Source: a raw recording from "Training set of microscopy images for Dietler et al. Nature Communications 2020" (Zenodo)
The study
The authors collected phase-contrast images of live budding yeast (Saccharomyces cerevisiae, W303 background) to train YeaZ, a neural network that segments yeast cells. Per the paper, cells grew in CellASIC microfluidic chips in synthetic complete medium with glucose, galactose or raffinose and were imaged at 60x. The collection includes normally growing, cell-cycle-arrested mutant and DNA-damaged cells.

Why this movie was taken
It is one of many recordings gathered as varied training examples, not to test a particular treatment, and it may be uneventful. Its genotype, sugar, treatment and any stimulus times are not recorded, and there is no designated control. It is one greyscale phase-contrast channel with no fluorescent marker; bright rims around cells are phase halos. There is a single panel, the authors' crop of a larger image; other crops with the same source name are inferred to come from the same field of view. It has 5 frames in stored order, inferred to be time order; the interval, whether it is even, and the real start and end times are unknown. The frame is 480 x 340 pixels at about 0.108 µm per pixel (inferred). Contrast is fixed across frames, and no registration was applied, so position shifts may not be cell movement.
Question the movie can be used to answer: what, if anything, changes in the number, size, shape, arrangement or internal appearance of the cells across the five frames?

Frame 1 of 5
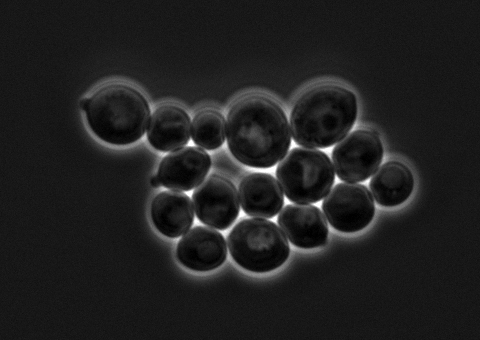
These budding yeast are growing as a single-layered colony, probably held flat by the microfluidic chip, and each cell can reproduce by pushing out a bud. In *S. cerevisiae* generally, a G1 cell grows until Cln–CDK activity commits it to Start. Cdc42 then polarises actin and secretion to one cortical site, where the wall yields and a bud emerges. The bud takes most of the new growth until mitosis and cytokinesis release a smaller daughter, which usually needs a longer G1.

About 16 cell bodies are packed together here, flattened where their walls press on neighbours. Diameters run from roughly 3.5 to 7 µm, a spread that fits a mix of young daughters and older mothers, although arrest or damage can also enlarge cells. The large cell at one end of the cluster and an oval cell on the same flank each carry a tiny dark knob on their free side, most likely a newly emerged bud, so at least these two seem to have passed Start. Paler areas inside several cells are probably vacuoles, which are less refractile than the dense cytoplasm; nuclei cannot be identified without a label.

The cells look intact. Later frames will test whether the knobs enlarge and new buds appear, as expected of cycling cells, or whether growth stalls.

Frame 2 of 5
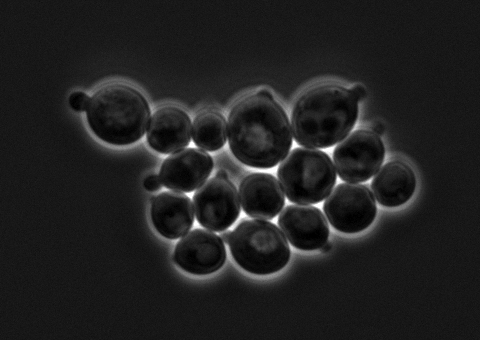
Many cells of the colony are passing Start close together, and new growth now goes into buds. The two knobs seen earlier have grown into rounded buds about 2 µm across, which confirms them as buds. At least five more cells now carry small ones, including both large cells along the upper edge, and one cell is budding into the gap inside the cluster. The large cell at the bottom has a probable bud beside its neighbour. Mother bodies barely enlarge, as expected when Cdc42-directed actin cables deliver secretory vesicles to the bud.

About half the cells have small buds and none has a clearly large one. An asynchronous culture would usually show a range of bud sizes, so these cells were probably held in a similar G1 state, perhaps by arrest and release or nutrient change. Chance is an unlikely explanation, because neighbouring colonies recorded under the same source name also show only unbudded cells and small buds at this frame. Large mothers with tiny buds fit continued growth during a delayed G1. No treatment is recorded, and division has yet to be seen.

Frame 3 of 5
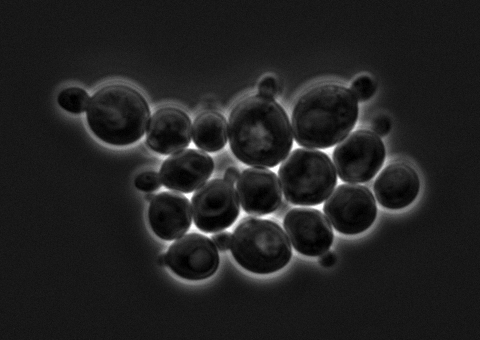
The budded cells are now in bud growth, most likely S/G2, with secretion still directed into the daughters. The large end cell's bud has lengthened from about 2 to 3 µm while its mother stays the same size. This bud and the one on the oval cell's flank are slightly elongated, consistent with growth focused at the tip. In budding yeast generally, mitotic Clb–CDK later redirects this polarised growth to make a rounder daughter (PMC2714844).

The largest bottom cell's probable bud is now clear. It grows into the gap beside its smaller neighbour, which has moved about 0.9 µm outward, probably pushed by turgor-driven bud expansion, since cells elsewhere in the cluster, such as the oval cell, hold their places.

Entry into budding continues: that displaced neighbour now has a small bud, the smallest upper cell has a faint, possible one, and the cell beside the oval cell's bud shows a tiny, possible knob. About five cells still appear unbudded, so passage through Start is staggered as well as clustered. Pale vacuolar regions change shape, though focus may contribute. No bud has visibly separated.

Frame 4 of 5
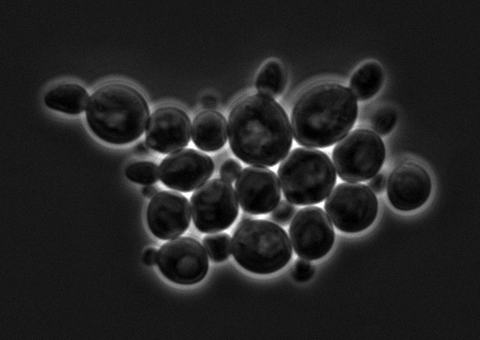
Bud entry has now spread to almost the whole colony: about 14 buds accompany 16 mother bodies. The faint bud on the smallest upper cell is now clear. Others have appeared or become distinct on either side of the oval cell's bud, inside the cluster and beside the outermost cell at the far end, though some parents are uncertain. With no bud yet visibly separated, this fits a loosely synchronous, staggered passage through Start. The biggest mothers tend to have the biggest buds, though the modest oval cell carries one of the larger ones. Size probably helps trigger Start, but whether dilution of the inhibitor Whi5 explains this is debated (PMC9284753), and larger mothers might also supply buds faster.

The oldest buds grow faster in length than width: the large end cell's reaches about 4.6 by 3.3 µm, suggesting continued polarised secretion at the tip. Growing buds also rearrange neighbours. One flattens into a wedge between the bottom cells as the smaller of them shifts about another 1 µm. Another probably pushes the outermost far-end cell about 1.4 µm away. A budded cell on the lower edge, next to a new interior bud, pivots by about 50° and carries its own bud round with it.

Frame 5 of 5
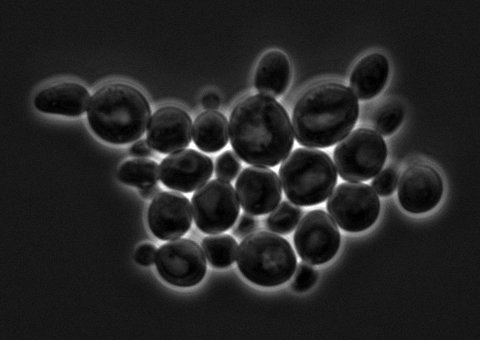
The colony is still in the budded part of the cell cycle, putting its growth into daughters rather than mothers. The large end cell's bud has lengthened from about 4.6 to 5.7 µm while barely widening, so its secretion is probably still focused at the tip. The large upper-edge buds also lengthen by about 1 µm and widen by only about half as much, becoming more elongated. They seem to follow the same polarised programme slightly later, and nothing here shows the change to uniform growth that mitotic Clb–CDK normally brings.

Bud growth now pushes the lower edge open. The largest bottom cell, which had held its place, is displaced about 1.5 µm outward. A new small bud has appeared in the widening space above it, its parent uncertain. Beside it, an older interior bud has grown from about 2.3 to 3.7 µm long and become angular as it fills its space. Together these buds probably push that cell out, along with the budded lower-edge cell next to it, which shifts about 0.7 µm. The outermost far-end cell moves a further 1.1 µm as the bud beside it enlarges. The cells on the other side of these gaps hardly move, which fits local pushing better than drift of the whole field.

Pale, probably vacuolar regions again change shape. Across five frames, buds multiply and grow, but none visibly separates, so the movie cannot distinguish normal cycling from a later arrest.

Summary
Budding yeast reproduce by polarised growth: after Start, Cdc42 generally directs secretion to one cortical site, so the bud grows while the mother barely enlarges. These events are ordered by frame because the real times are unknown.

- Frame 1: About 16 mostly unbudded cells, roughly 3.5 to 7 µm across, form a packed single layer. Two carry clear knobs.
- Frame 2: The knobs become buds, and at least five more cells show small ones.
- Frame 3: Early buds lengthen and stragglers begin to bud.
- Frame 4: About 14 buds are visible, including several in internal gaps. A budded lower-edge cell pivots by about 50°.
- Frame 5: About 15 buds are present. The largest bottom cell is pushed about 1.5 µm outward as buds grow above it. The large end cell's bud has grown from a tiny knob to about 5.7 µm long, while its mother stays near 6.7 µm.

Bud expansion, driven by turgor against a yielding wall, probably pushes neighbours apart. Most cells thus pass Start within the movie and invest in daughters. No bud visibly separates, and no cell visibly lyses.

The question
The number of mother bodies stays near 16, while clear buds rise from two to about 15 (frames 1 to 5). Buds enlarge and most upper-edge buds become oval; the end cell's becomes long. Interior buds turn angular in confined gaps (frames 4 and 5). The large early-budding mothers stay about the same size, while some smaller, later-budding cells widen by about 5%, mostly before or around bud emergence, as expected if a G1 cell grows all over before Start; this change is close to the limit of measurement. The packing loosens as the outermost far-end cell moves about 3 µm away, mostly after frame 3, and as the bottom cells are displaced. Pale, probably vacuolar regions change shape, though focus may contribute.

The movie answers clearly for bud number and size, and partly for arrangement and internal appearance. Some parents are ambiguous, and it cannot show rates, nuclear events, cause or completed division.

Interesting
1. Loosely synchronous budding. Few cells are clearly budded in frame 1 but most are by frame 4. Neighbouring colonies recorded under the same source name do the same, starting almost entirely unbudded. This could mean release from G1 arrest or a nutrient shift; yeast blocked before budding in other work keep growing all over and become large (PMC6303054). Confidence is high for the clustering and low for the cause. Whi5–GFP exit from the nucleus, imaged across a known release and in an untreated control, would test it.

2. Persistent tip growth. The end cell's bud lengthens from about 4.6 to 5.7 µm between frames 4 and 5 with little widening. It is the oldest bud here rather than an exceptional one: upper-edge buds are also becoming more elongated, and the longest buds in neighbouring colonies are similar. Low Clb–CDK activity at this stage, or a Swe1 delay, could prolong tip growth. The elongation is clear, the mechanism only a guess. Polarity and spindle markers, with *SWE1* deletion, would test it.

3. Buds as mechanical wedges. Interior buds become angular while adjacent cells shift by 0.7 to 1.5 µm and cells across the gap stay put, suggesting that growth pressure both reshapes buds and rearranges the colony. Confidence is moderate to high: stage drift is only about 0.1 to 0.2 µm per frame, but flow could still help move the edge cells. Imaging with a wall or bud-neck label, in looser and tighter chambers, would test it and settle parentage.

